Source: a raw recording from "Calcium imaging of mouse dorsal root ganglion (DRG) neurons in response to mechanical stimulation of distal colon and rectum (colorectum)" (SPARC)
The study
The authors record sensory neurons in mouse dorsal root ganglia (T12 to S1) kept alive ex vivo and still connected to the distal colon and rectum (colorectum), to characterise their responses to mechanical and chemical stimuli and map where responding neurons lie.

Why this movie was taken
It is one of many recordings across mice, ganglia and stimuli, not chosen for what it shows. It films the L2 ganglion of a female, 19.5 weeks, zymosan group. VGLUT2 neurons express GCaMP6f (brighter when calcium rises). The file name suggests graded colorectal distension (15 to 60 mmHg), but this is not certain; onset times are not recorded. Only a small share of a ganglion's neurons serve the colon. Widefield; 175 frames, one in 12 of 2100 kept, over about 35 s (timing inferred from this mouse's other recordings), so brief events can be missed. Scale unknown. Top: fluorescence, reduced in size. Bottom: same field, aligned, each spot's rise over its baseline relative to its surroundings (black none, white 4%), lightly smoothed in space and time. It hides field-wide changes; movement, focus shifts or debris can also light it up, and rings or crescents are probably dust.

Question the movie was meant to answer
Do any neurons in this ganglion change their calcium signal during the stimulus, and if so which, when and where?

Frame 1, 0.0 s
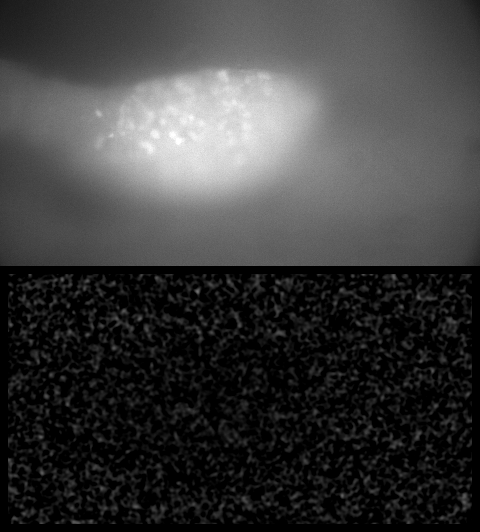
The L2 dorsal root ganglion holds the cell bodies of pseudounipolar sensory neurons, each sending one axon branch to the periphery and one to the spinal cord. When the colorectal wall is stretched, mechanosensitive endings fire, and spikes travelling up the axon can invade the soma, where voltage-gated calcium channels open and GCaMP6f brightens; as calcium is cleared the signal from a single spike fades within a fraction of a second, fast enough for separate spikes to be told apart up to about 4 Hz in such ganglia [PMC6513768]. The experiment asks which VGLUT2 neurons do this, probably during graded distension. Other work places mouse distal colon afferents mainly in L6, with fewer in S1 and T13 to L1 [PMC11263295], so L2 lies near the edge of the upper group and few or no responders would be unsurprising. Intracolonic zymosan is used to sensitise the colorectum to distension, and has been described as a noninflammatory model of visceral hypersensitivity [PMC3477568]; it might lower thresholds here.

At the start the ganglion appears quiet. Dozens of somata glow individually along its upper part and toward the tapering end, where it probably joins nerve or root, while the rest is a diffuse glow from neurons out of focus. The brightest cells need not be active, since resting brightness also depends on indicator expression and depth. The rise map shows only fine speckle, equally present outside the ganglion, so no neuron stands above its baseline yet.

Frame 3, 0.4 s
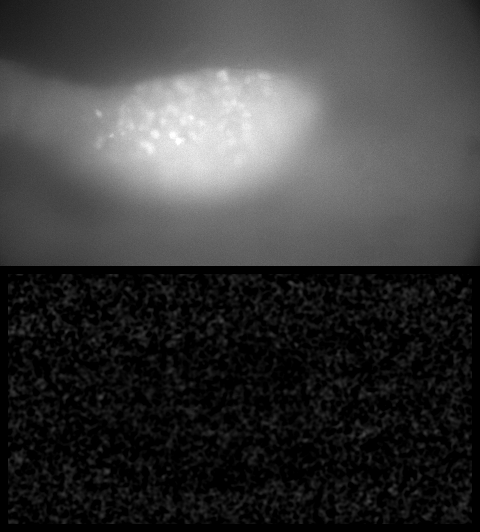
The ganglion's neurons stay at rest over these 0.4 s. The same somata glow with the same relative brightness, and no soma-sized spot rises above baseline within the ganglion. The speckle in the rise map weakens everywhere, including outside the ganglion where there are no cell bodies, so it is noise (the smoothing probably has fewer frames to average at the very start) and not calcium falling in cells.

GCaMP6f brightens within tens to hundreds of milliseconds of a spike burst and fades more slowly, so a strong burst in an in-focus soma should have left a trace here. One or two spikes, or activity in the deep, blurred neurons, could still go unseen. The quiet probably means that the stimulus has not yet begun or that few of these cells serve the colorectum; without an onset time, the two cannot be told apart.

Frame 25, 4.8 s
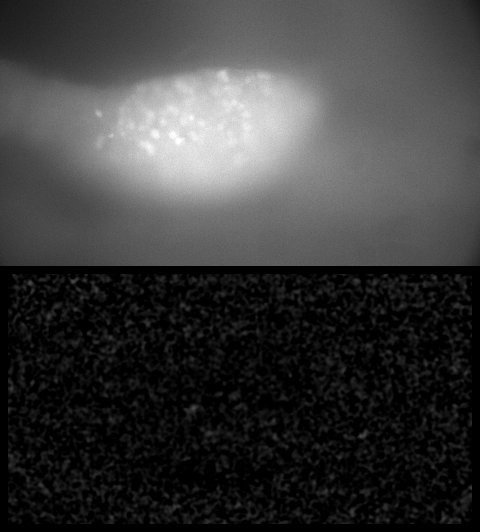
The L2 neurons stay quiet through 4.8 s, with no convincing calcium response in any soma. The same cells remain the brightest, as expected if their glow reflects resting GCaMP6f level and depth more than firing. At the end, one faint patch rises inside the ganglion, beside the brightest pair of somata. It has no clear build-up before it, and an equally weak spot appears in the tissue outside the ganglion, where no somata are visible, so for now it counts as noise. If it is a neuron starting to fire, it should strengthen and hold a soma-sized outline in the next frames.

Over these four seconds, sustained firing in an in-focus neuron should have been visible, since repeated spikes would keep somatic calcium raised across several sampled frames. The visible cells therefore show no strong ongoing discharge, despite the zymosan treatment. Isolated spikes, or activity in deeper, blurred cells, could still escape detection.

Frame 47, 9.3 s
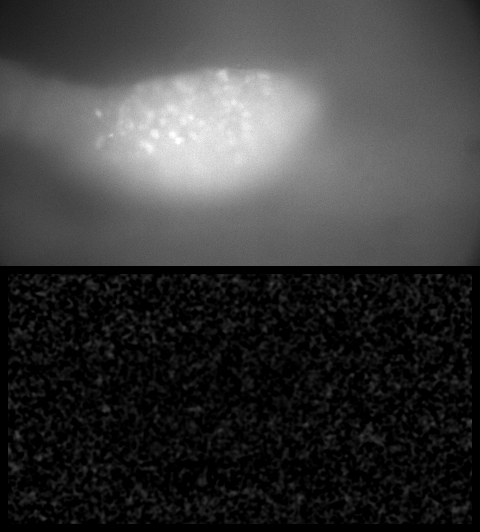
The L2 neurons remain quiet through 9.3 s, and no soma shows a calcium rise that builds and holds. The faint patch beside the brightest pair of somata failed the test set earlier: it weakened by nearly half within a second and did not strengthen into a soma-sized signal. It has not vanished, however. A faint trace keeps flickering there, and a similar weak one flickers among the cells farther from the taper. Two weakly firing neurons could do this, but a fixed blemish, such as dust in the optics, is a simpler reading.

The weak spot outside the ganglion also comes and goes in roughly the same area, where no somata are visible. It needs no neuron, so it probably shares that cause or reflects slight movement of out-of-focus tissue.

If distension has already begun, it has not driven strong, sustained firing in any in-focus neuron here. If it has not, this is simply a longer baseline, showing little spontaneous discharge in the visible cells.

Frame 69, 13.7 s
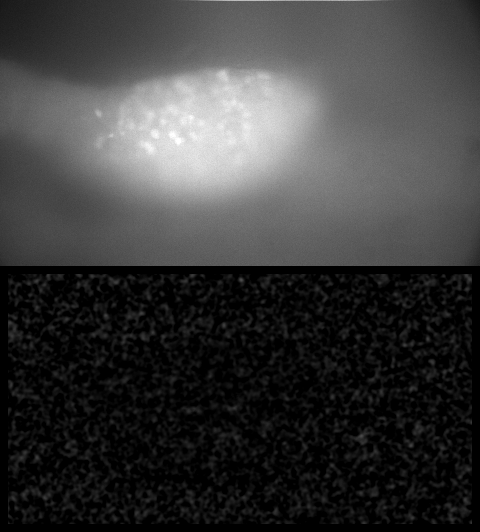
The L2 neurons are still at rest through 13.7 s, and no soma shows a calcium rise that builds and holds above speckle. A barely visible, elongated smudge beside the brightest pair of somata recurs at several moments, as does its weaker partner among the cells farther from the taper. Neither strengthens nor rounds into a soma. The smudges lie beside dark patches that hold no bright somata, and a spot outside the ganglion flickers too, so the edges of dust shadows explain them better than firing, though weak, irregular spiking cannot be excluded.

The in-focus somata keep their brightness relative to their surroundings and stay equally sharp, so there is no sign of calcium entry or of a focus change that could hide it.

The longer quiet strengthens the case that the visible neurons have little spontaneous discharge. It does not yet show that they ignore distension, because the stimulus may still lie ahead.

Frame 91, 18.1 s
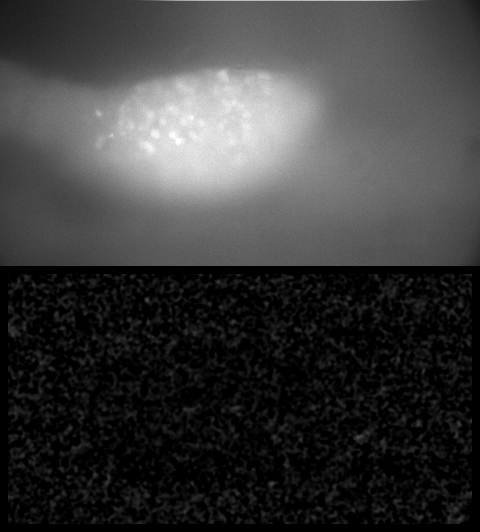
The L2 neurons stay at rest through 18.1 s, now about halfway through the recording, and no soma shows a calcium rise that builds and holds. The ganglion itself moves very slightly: from about 14.3 s it edges toward its upper border by a small fraction of a soma's width, a thin blank margin opens from about 15.9 to 17.1 s, and the tissue is back by about 17.5 s.

The faint smudges among the somata weaken during this small shift and return after it. Firing neurons need not follow such movement, whereas the edges of dust shadows would, so the case for dust grows. The patch outside the ganglion, where no cell bodies are visible, is again as noticeable as either smudge.

A small shift held for about three seconds and released could be a faint pull from a distending colorectum, though bath flow could do the same. If pressure steps have already begun, the in-focus neurons have not responded with strong, sustained discharge, which would be plausible if few or none of them serve the colorectum. Brief or deep activity could be missed.

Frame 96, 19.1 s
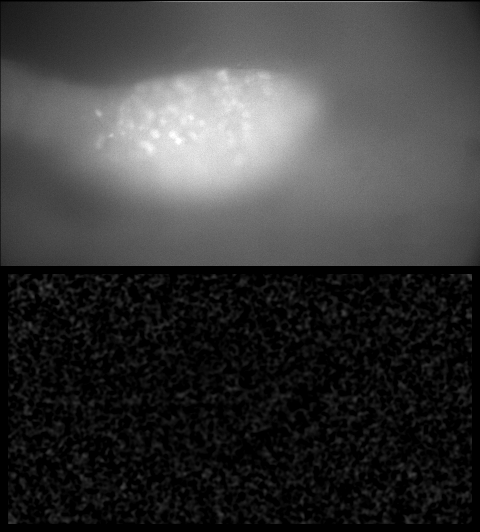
The ganglion begins to shift at about 19 s, and its L2 neurons stay at rest, with no soma showing a calcium rise that builds and holds. The faint smudge beside the brightest pair of somata shows weakly around 18.3 to 18.7 s, then vanishes by 19.1 s just as a thin blank margin opens in the aligned picture. The patch outside the ganglion fades at the same moment. Neurons clearing calcium would not be expected to dim in step with a place without visible cell bodies and with the movement, so both are probably the edges of dust shadows.

The preparation has so far moved by only a small part of a soma's width. A pull transmitted from a distending colorectum could do this, but so could bath flow or vibration, so it does not by itself date the stimulus. The in-focus somata keep their relative brightness through the shift, so no strong discharge accompanies it so far. A pressure step just beginning might still recruit neurons in the coming seconds.

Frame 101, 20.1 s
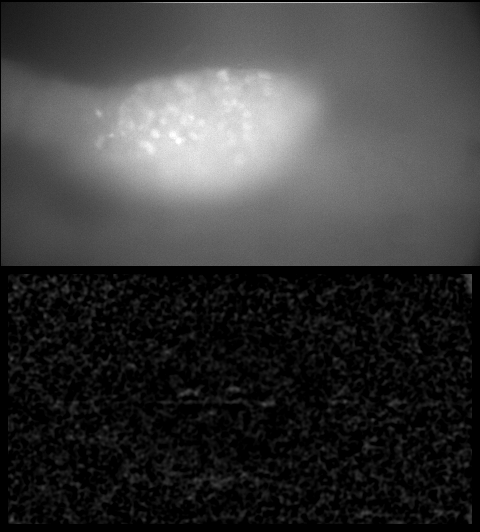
The ganglion is being displaced slowly, and none of its neurons yet shows a convincing calcium response. From about 19.3 s two faint streaks rise within the ganglion, one beside the brightest pair of somata and one among the cells farther from the taper, and both hold to 20.1 s. They outlast the earlier flicker, but they are thin and flattened rather than soma-shaped. They strengthen as the blank margin widens, along with weak rises at the field's corner and beyond the ganglion's lower border, and they lie just above the places where the earlier smudges were lost. The straight line crossing several cells is probably a camera feature displaced by the alignment, since no neuron or axon bundle would draw it so level.

Dust shadows shifted by the alignment would lose one rim and gain the other in this way, so dust explains the streaks better than firing, although weak activation of two neurons cannot be excluded. The gradual drift might be a pull from a filling colorectum, which could also begin exciting its afferents. A real response should round into a soma and change independently of the drift.

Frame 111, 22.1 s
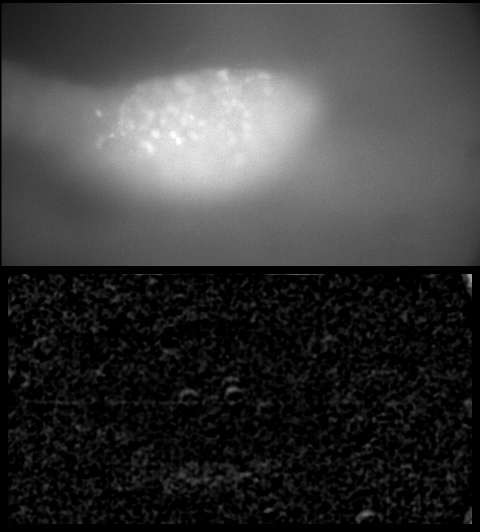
The ganglion keeps drifting slowly, and its neurons still show no convincing calcium response. By 20.5 s the two streaks within it have curved into thin arcs, which hold to 22.1 s without filling into somata. Both arcs open the same way, and a similar one strengthens well outside the ganglion, where no cell bodies are visible. Two firing neurons would not be expected to share that form with empty background. Dust fixed in the optics, carried across the tissue as alignment follows the drift, explains all three.

The weak, broad band along the ganglion's lower border fits its bright edge shifting or changing focus better than many deep neurons firing together, though a little blurred activity cannot be excluded.

The in-focus somata keep their relative brightness. If the drift is a pull from a distending colorectum, it has so far recruited no strong discharge among them.

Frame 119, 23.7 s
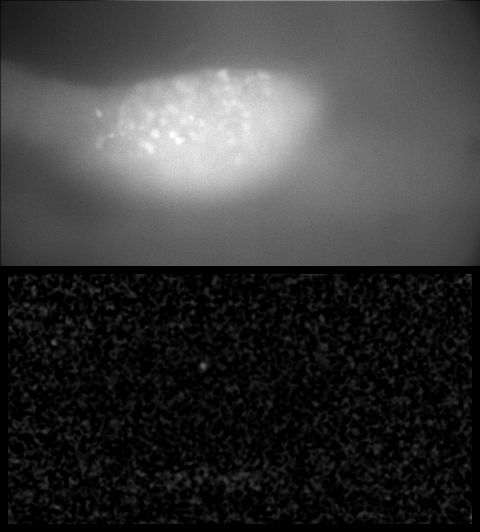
One neuron in the upper middle of the ganglion is probably responding, the first candidate to pass the earlier test. From about 22.2 s a compact spot rises between the brightest pair of somata and the upper border, somewhat farther from the taper than that pair. It climbs for about 0.7 s, reaches its height near 22.9 s and holds, with one small dip, to 23.7 s, brightening the tissue there by about 2% over its surroundings. It is as wide as the in-focus somata and has no dark partner. No distinct soma stands out there at rest, so the cell is probably dim or a little below focus. A rise that builds and holds for over a second suggests repeated spikes letting in calcium faster than it is cleared.

Meanwhile the displacement reverses abruptly between 23.5 and 23.7 s, by nearly half a soma's width, and the arcs inside and outside the ganglion vanish with it, supporting dust. The candidate stays fixed to the tissue and undimmed, so neither dust in the optics nor the movement explains it. The same spot brightens in a second distension recording of this ganglion, before any comparable shift, which makes a neuron more likely still.

The other in-focus somata stay at rest. The response begins about three seconds into the displacement, so if that marks a pressure step, this is not a prompt onset response; spontaneous firing is equally possible.

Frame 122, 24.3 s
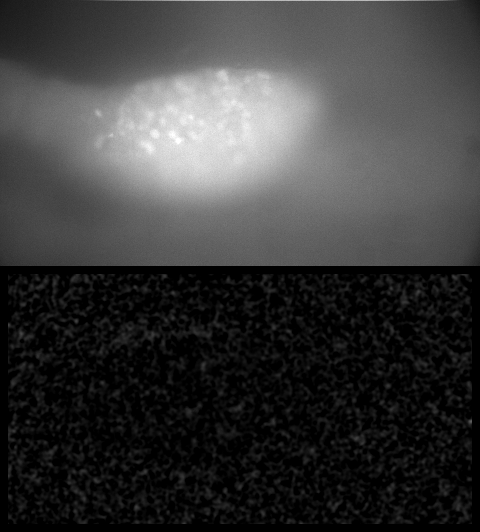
The candidate neuron's signal falls but does not end, which fits firing that slows and calcium being cleared from the soma. The spot is still distinct at 23.9 s, drops to about half its height by 24.1 s and then holds there to 24.3 s, still above the speckle and still in the same place. After about two seconds in all, it has lasted longer than one spike's calcium signal would, so a run of spikes is more likely than a single one.

The fall comes after the tissue has already returned: the displacement reversed by 23.7 s and the tissue now stays near its earlier position, shifting by only a tiny fraction of a soma's width. An edge or dust shadow created by the displacement should have gone with it, as the arcs did. The weak band at the ganglion's lower border fades and a fainter one shows along its upper border, as expected of edges shifting or changing focus.

No other soma is recruited. If the displacement was the pull of a pressure step, this cell kept firing or clearing calcium briefly after its release.

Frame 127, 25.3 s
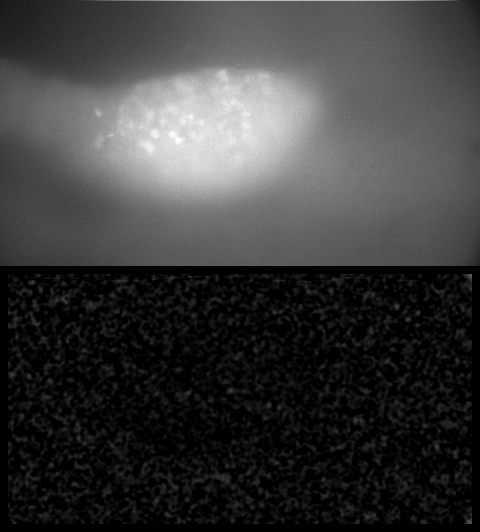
The candidate neuron in the upper middle returns to rest, and the other L2 neurons stay quiet. Its signal holds at about half its height to 24.5 s, then declines through 24.9 s and is lost in the speckle by 25.3 s, about three seconds after it began. This two-stage fall, rapid and then slow, fits a main run of spikes followed by sparser firing or slow clearance of calcium. It does not fire again in this interval.

The tissue lies near its earlier position for nearly all of this time, so the tail of the signal is not an effect of displacement. The band along the upper border fades, and by 25.3 s a faint one returns at the lower border as a thin margin line reappears, perhaps the start of a new shift. The smudges beside the brightest pair and elsewhere flicker back weakly while the tissue is undisplaced, as dust rims would. If the arcs return with a new shift, dust gains support; a responding soma should brighten independently of it.

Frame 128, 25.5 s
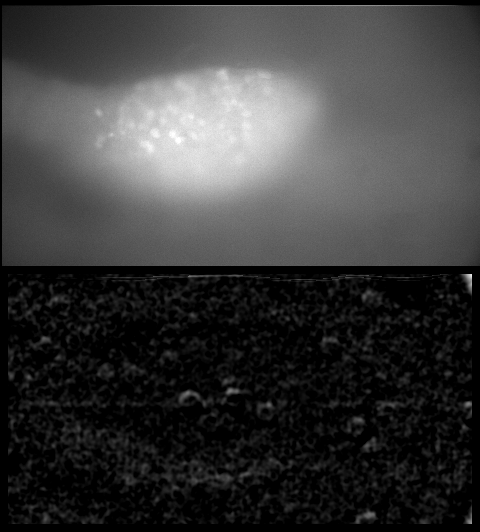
The ganglion is jolted sideways, and none of its neurons shows a calcium response to go with it. Within about 0.2 s the blank margin widens along the top and opens beside the tapering end, so the tissue has moved toward its upper border, by most of a soma's width, and slightly toward the taper, much faster than the drift near 19 to 20 s. The arcs return at once, beside the brightest pair of somata and among the cells farther from the taper, together with similar marks outside the ganglion and the straight line across the field. This is the return predicted for dust and camera features fixed in the optics, and it strengthens that explanation.

The in-focus somata keep their relative brightness, although some near the upper border soften slightly, probably from a small focus change. The candidate neuron's site shows nothing above speckle even though the movement is larger than before, so movement alone does not light it up. A sudden pull from a distending or contracting colorectum could cause such a jolt, but so could bath flow or handling. If it marks a pressure step, any afferent response may still follow.

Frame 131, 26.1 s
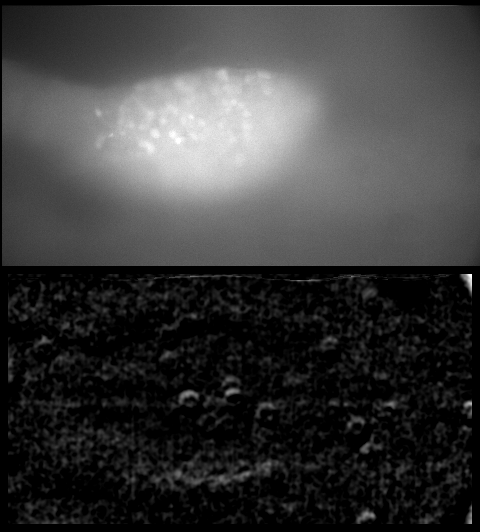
The ganglion stays displaced after the jolt, and its neurons still show no convincing calcium response. The arcs inside and outside it brighten together by 25.7 s and then hold almost unchanged to 26.1 s, a fast step and plateau that fits dust offset by a held shift, with temporal smoothing slowing the rise. Neurons with different inputs would not be expected to share this time course with cell-free background.

The band along the lower border strengthens, while a dark strip runs inside the upper border beneath a thin, wavy line. These opposite changes at the two edges suggest that the tissue has tilted, deformed or changed focus slightly.

The neuron that signalled before the jolt stays silent. A weak, elongated mark near the upper border appears with the arcs, but it lies several soma widths from that cell, toward the taper, so it is another movement mark and not renewed firing. A held shift could be a maintained pull from a distending colorectum, but no in-focus soma has yet followed it with strong discharge.

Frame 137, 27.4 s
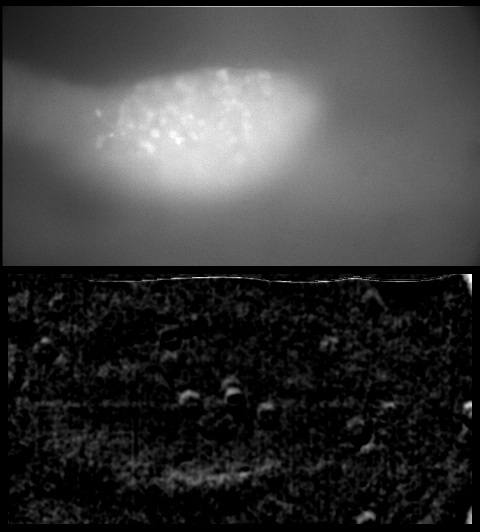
The ganglion creeps a little further in the direction of the jolt, and its neurons still show no convincing calcium response. From about 26.8 s the line along the top margin becomes continuous and brighter, showing that the displacement is growing slowly. Such creep could be soft tissue yielding to a maintained pull, perhaps from a distended colorectum, but settling or bath flow would look similar.

The arcs hold their places and fill into caps above dark patches. A firing soma should brighten as a whole, whereas a dust shadow displaced by the alignment leaves just such a bright–dark pair, which further supports dust. The weak, irregular mark near the upper border keeps company with the arcs and lies well toward the taper from the earlier responding neuron, whose own site stays at speckle level.

Nearly two seconds after the jolt, the in-focus somata keep their relative brightness. If the jolt marked a pressure step, these cells show no sustained discharge of the kind slowly adapting stretch afferents would give; a brief onset burst of a few spikes could have been missed.

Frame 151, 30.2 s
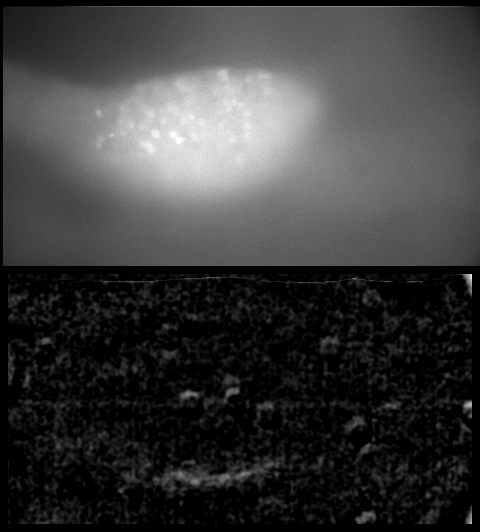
The ganglion stays displaced to 30.2 s, with very little further creep, and still without a convincing calcium response. The bright line along the top margin has thinned by 27.8 s and the displacement toward the upper border no longer grows measurably, though the margin beside the taper widens slightly near 29.8 s. The arcs hold until about 30.0 s, then weaken together by 30.2 s, among the somata and in the cell-free background alike. The margins have not yet closed at that moment, so this dimming is probably the time-smoothed rise map anticipating a change rather than slow relaxation, and its unison again speaks against several neurons clearing calcium. The band along the lower border grows during the hold and persists, so tilt or defocus remains.

Near the upper border, several soma widths toward the taper from the earlier responding neuron, a faint ring with a brighter patch below it comes and goes. A ring around a dark centre suggests dust. The neuron's own site stays at speckle level throughout.

The in-focus somata keep their relative brightness nearly five seconds after the jolt. If it marked distension, no sustained afferent discharge followed in these cells, though deep or brief activity could be missed.

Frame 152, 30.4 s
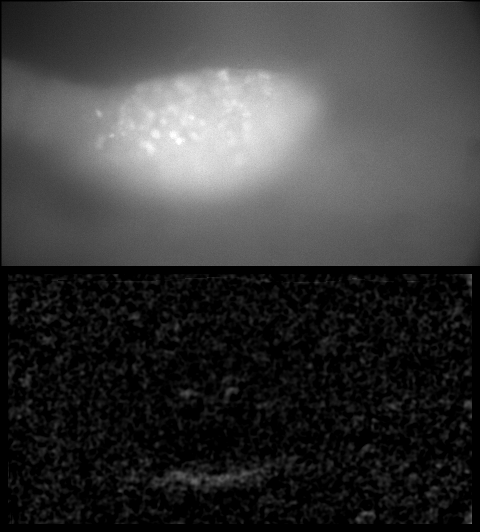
The ganglion springs most of the way back toward its earlier position within about 0.2 s, and no neuron fires visibly with the release. The blank margins beside the upper edge and the taper nearly close, and the arcs among the somata, the marks in cell-free background and the straight line all dim sharply together. Separate neurons clearing calcium would not dim in step with empty background, so this again favours dust.

The ring near the upper border breaks up with them. The neuron that signalled earlier stays silent through the release. The band along the lower border is weaker but persists, so some tilt or defocus probably remains.

This is the second displacement to be held for about five seconds and released, and it is about twice the first. In comparable experiments the colorectum is distended in 5 s steps of 15, 30, 45 and 60 mmHg [PMC6513768], and other distension recordings in this dataset show similar held shifts at similar times. The two shifts are therefore probably the pull of the stronger pressure steps, though pressure itself is not shown. The in-focus somata keep their relative brightness, so neither the hold nor its release has driven strong discharge in them.

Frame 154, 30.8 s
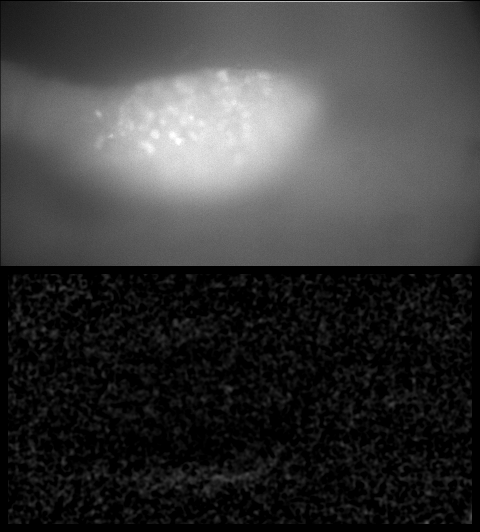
The ganglion finishes settling after its quick return, and its neurons are back at rest with no visible calcium response. The last traces of the arcs among the somata sink into speckle by 30.6 to 30.8 s as the narrow margin beside the taper closes. No soma lights up during the release, and none stays bright after it, so the arcs behaved as movement-dependent marks to the end.

The band along the lower border fades more slowly and is only faint by 30.8 s, which fits tilt or defocus recovering slightly after the sideways shift. A very weak, diffuse rise shows along the upper border, well away from the neuron that signalled earlier. It resembles the swap between the two borders seen around 24 s and has no soma outline, so a shifting edge explains it.

If a pressure step has just ended, the in-focus cells show no strong off-response so far. Brief spiking or activity in deep cells could still be missed.

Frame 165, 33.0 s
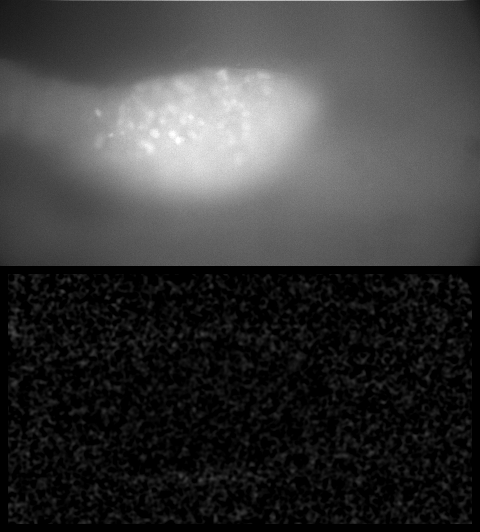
The L2 neurons stay at rest through 33.0 s, and no soma shows a calcium rise after the tissue's quick return. About 2.6 s have now passed since that release, long enough for repeated firing at the end of a pressure step to have shown in an in-focus soma. Any strong, sustained off-response in these cells is therefore unlikely, though a few spikes or deep activity could be missed.

The band along the lower border lingers to about 31.8 s, nearly disappears by 32.2 s, then returns very faintly. This waning over more than a second probably reflects slow recovery of tilt or focus after the faster sideways return; the slightly crisper somata fit that. The weak rise along the upper border sinks into speckle without forming a soma outline, and the neuron that signalled earlier stays silent. The arcs also stay absent while the tissue is near its earlier position, as expected of dust.

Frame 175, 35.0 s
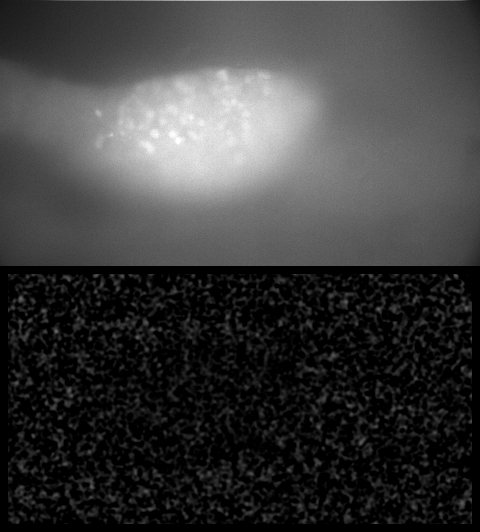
The L2 neurons end the recording at rest, with no soma rising above speckle between 33.0 and 35.0 s. The lower border's band is lost in the speckle and the arcs stay absent, so the tissue is now nearly still. The speckle strengthens at 35.0 s across the whole field, including where there are no cell bodies. This mirrors the first frames and probably reflects smoothing with fewer frames at the end, not neurons becoming active.

Over the whole movie, one neuron in the upper middle gives a probable calcium response, from about 22.2 to 25.2 s. It stayed fixed in the tissue while the ganglion moved, and it did not recur during the larger displacement or afterwards. If the two held displacements were pressure steps, it fired late in the weaker one, outlasted it and ignored the stronger, which is unlike an afferent that encodes pressure; spontaneous or otherwise driven firing is more likely. The other in-focus cells probably include few or no colorectal afferents driven strongly by distension, which is plausible for L2. Without a recorded onset time, their silence cannot show that they are insensitive to stretch, and brief or deep activity could have been missed.

